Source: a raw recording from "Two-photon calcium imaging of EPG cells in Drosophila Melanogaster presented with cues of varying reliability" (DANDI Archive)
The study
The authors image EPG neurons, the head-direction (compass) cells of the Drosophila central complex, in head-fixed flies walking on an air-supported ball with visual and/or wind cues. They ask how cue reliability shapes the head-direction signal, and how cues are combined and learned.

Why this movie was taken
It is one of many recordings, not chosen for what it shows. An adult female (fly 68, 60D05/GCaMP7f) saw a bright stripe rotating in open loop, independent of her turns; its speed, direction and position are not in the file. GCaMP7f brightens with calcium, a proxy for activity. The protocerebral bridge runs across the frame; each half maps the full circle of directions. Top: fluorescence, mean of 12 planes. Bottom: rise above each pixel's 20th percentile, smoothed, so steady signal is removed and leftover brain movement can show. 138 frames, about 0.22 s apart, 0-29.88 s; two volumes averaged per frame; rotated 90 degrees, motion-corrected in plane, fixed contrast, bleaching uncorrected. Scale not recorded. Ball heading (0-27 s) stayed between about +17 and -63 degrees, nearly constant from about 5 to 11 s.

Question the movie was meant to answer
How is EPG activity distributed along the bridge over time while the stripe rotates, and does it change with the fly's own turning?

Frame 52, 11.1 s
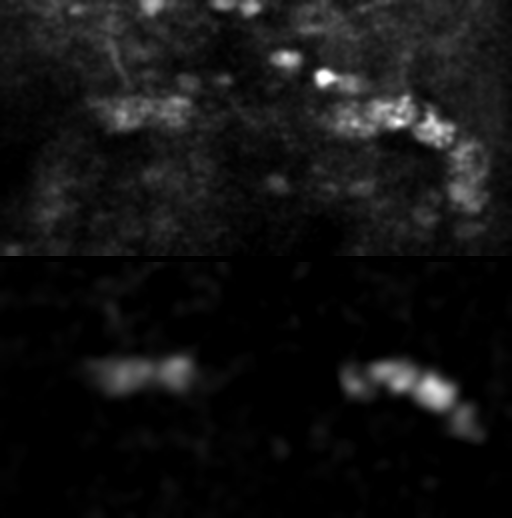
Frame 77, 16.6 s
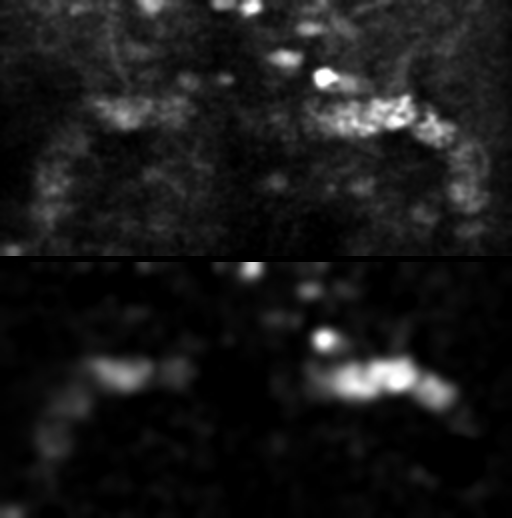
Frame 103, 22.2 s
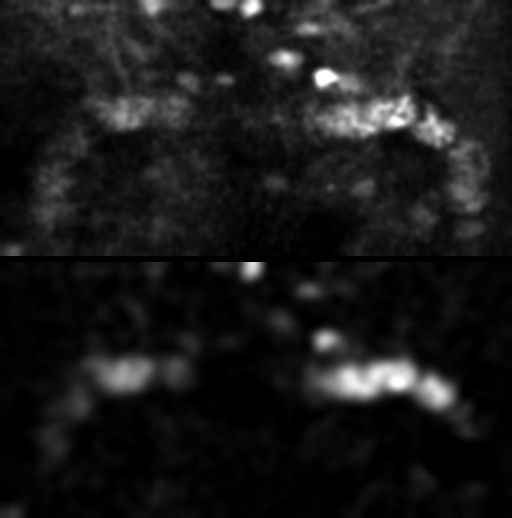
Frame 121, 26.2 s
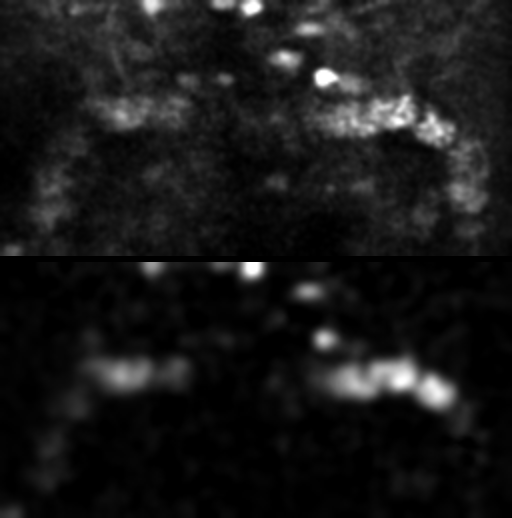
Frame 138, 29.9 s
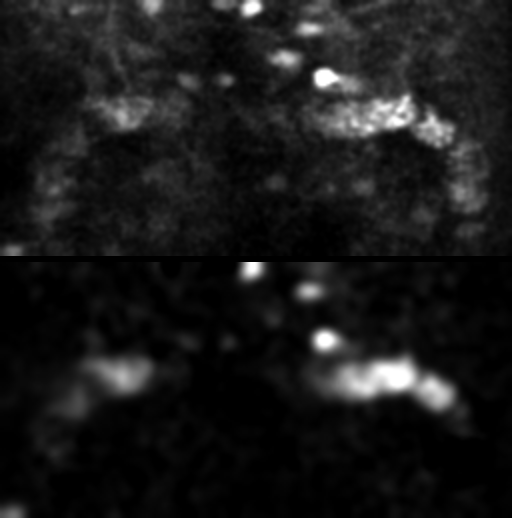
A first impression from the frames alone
Near-skipping of the right tip is intermittent from about 14 s, not confined to the last two laps. Seen: in the kymograph's lower trace the tip signal is faint near 16, 23 and 29 s and almost absent near 27 s, yet clear near 18, 19.6, 21 and 25 s. Contact-sheet frames at 14.4, 16.1 and 23.8 s show a nearly empty tip with the other half's outer end and right medial glomeruli active, while 17.9, 19.6 and 25.5 s show a bright tip. Several weak-tip laps follow a narrower or dimmer lateral mid-arm pass (about 15, 22.5, 26.3 and 28.2 s), whereas the brightest, widest pass (24.4 s) precedes a clear tip. Inference: whether the bump enters the sector may be set before it gets there, for example by bump strength or by her own turning adding to or subtracting from the visual shift. The link is imperfect, because dim laps before 12 s still reach the tip and the pass near 16.9 s is followed by a clear tip. The note that only the last two circuits look incomplete should therefore be widened.

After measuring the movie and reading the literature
Fly compass under-fills one direction on some laps
While a fly watches a stripe circling at a steady rate, its compass activity goes round once every 1.9 seconds, but on 4 of the 8 laps after 14 seconds the cells for one direction light up only weakly, mostly in both halves of the brain structure together and with little change in lap timing; why is not known.

Tests the claim needs but could not have: plane-resolved data for this movie, stripe position, turning velocity finer than 1 s, and opposite rotation. Replication in fly 63 came out against it: 0 weak laps of 9.

As the stripe circled, EPG activity went round the bridge once per 1.900 s, 189 deg/s. The reader's observation holds: on 4 of 8 laps after 14 s the right tip is weak (dF/F 0.25-0.40, near 15.5, 23, 27 and 29 s) and on 4 of 8 clear (0.64-0.95) (frames). The frame at 14.4 s is only the end of a normal lap, and weak laps also occur earlier (9.2 s). The contrast depends on baseline: about 4-fold above the 20th percentile, but trough-to-peak rises are 0.32-0.62 against 0.64-1.04.

Each half of the bridge carries the full ring, so the tip has a partner beside the midline on the left. It was weak on 4 of 4 weak laps and clearly bright on 3 of 4 clear ones (r=0.93 over 9 late laps; but 0.29 over 6 early laps). Tip-only motion or focus loss is therefore unlikely. The 12-plane mean, two-volume averaging and 20th-percentile subtraction could not easily weaken two distant places together: shifts are about 0.1 px and sampling gives at most 16%. Baseline subtraction does inflate the apparent size.

The interpretation is partly right. After 12 s a stronger mid-arm pass precedes a fuller tip (r=0.80, n=9), but not before 12 s (0.02) or over all 15 laps (0.18), and the medial side of the bump goes the other way. What predicts the tip is the adjacent flank, partly the same activity. Turning is not shown to matter (rho -0.41 and 0.43, n=13) but cannot be excluded. The next sector lights within 0.05 s of schedule on weak and strong laps, so 'skipping' means under-filling, not mistiming.

Is this sector special? Evidence is mixed. In 8 late laps one component takes 81% of normalised variance, mostly here; in plain dF/F this sector's share is 39%, and in 6 early laps only 7-8%, with variation elsewhere. In the same fly's slow movie the bump stepped fastest past this sector once (84 deg in 0.65 s, ball still), leaving the tip at 1.1 against 3.2 on the next pass, but another sector also showed quick steps.

Seen: bilateral, lap-by-lap variation in ring recruitment with timing kept, in one fly, one movie. Untested: cause, including learned inhibition, the missing arena panel and movement gain. Bump amplitude is already known to vary with cue (PMC12321575) and angular velocity (PMC5440168); only the lap-by-lap, part-ring form was not found.

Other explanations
1. Tip leaves the volume, or local motion. Against: the distant partner is weak on the same 4 of 4 laps; shifts tiny. Plane-resolved data were not available. Probability 0.04.
2. Sampling beat between 0.22 s frames and a 1.9 s lap. Against: simulation at most 16%. Probability 0.03.
3. Own turning. Net turn rho=-0.41 (p=0.16), absolute turn 0.43 (p=0.14), 13 laps, heading once per second, none recorded for the last two laps: under-powered, not excluded. A shift should change arrival time, which it does not by more than 0.05 s; a gain effect remains open. Probability 0.2.
4. Whole-bump strength or arousal. Against: next-sector amplitude anticorrelates with the tip after 12 s (r=-0.84). Before 12 s the whole profile varies, so it may matter there. Probability 0.15.
5. Wider or skewed bump flank. Lateral arm and tip rise together while the medial side falls; mid-arm dwell correlates after 12 s (rho 0.85, n=9), all laps 0.47, p=0.08. Not separable from sector gain here. Probability 0.35, overlapping with the best explanation.
6. Baseline choice exaggerates the contrast: true in part; trough-to-peak rise still separates weak from clear laps by a small margin (0.62 vs 0.64).

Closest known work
Nearest: PMC12321575 (source; opened, passages). Same cells, cue and data; reports that bump width and amplitude vary with cue intensity and familiarity. Left as new: lap-by-lap amplitude change concentrated in part of the ring while timing holds.
PMC5440168 (Turner-Evans 2017; opened, passages): E-PG bump amplitude varies with angular velocity, and cue jumps can reset the bump; whole-bump amplitude, mostly darkness.
PMC11537979 (Noorman 2024; opened, passages): small ring networks can have orientation-dependent bump velocity and drift; darkness, no visual drive, no lap-by-lap amplitude.
PMC12724720 (octopamine and head-direction plasticity; opened, passages): learned visual inhibition; no open-loop laps found in the passages read.
PMC4704792 and PMC7753972: tried, not in the open collection, so older EPG visual work could not be checked.

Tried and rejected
Unwrapped population-vector phase reverses on weak laps at this speed and was not used there. Whole-movie prediction from mid-arm strength failed. Faster crossing on weak laps (rho 0.80 from frame-quantised peaks) vanished with half-height times (rho -0.10). A uniquely marginal sector, claimed in my first draft, did not survive: early laps vary elsewhere, PC1 share falls without normalisation, and in the slow movie another sector also shows fast steps (41 deg in 0.65 s at 7.4-7.9 s, vs 84 deg at 15.3 s). Stripe speed cannot be assigned: 189 deg/s lies between nominal 180 and 200; fly 63 gives 189.3. Late laps were chosen after the reader's remark, so p values are descriptive.

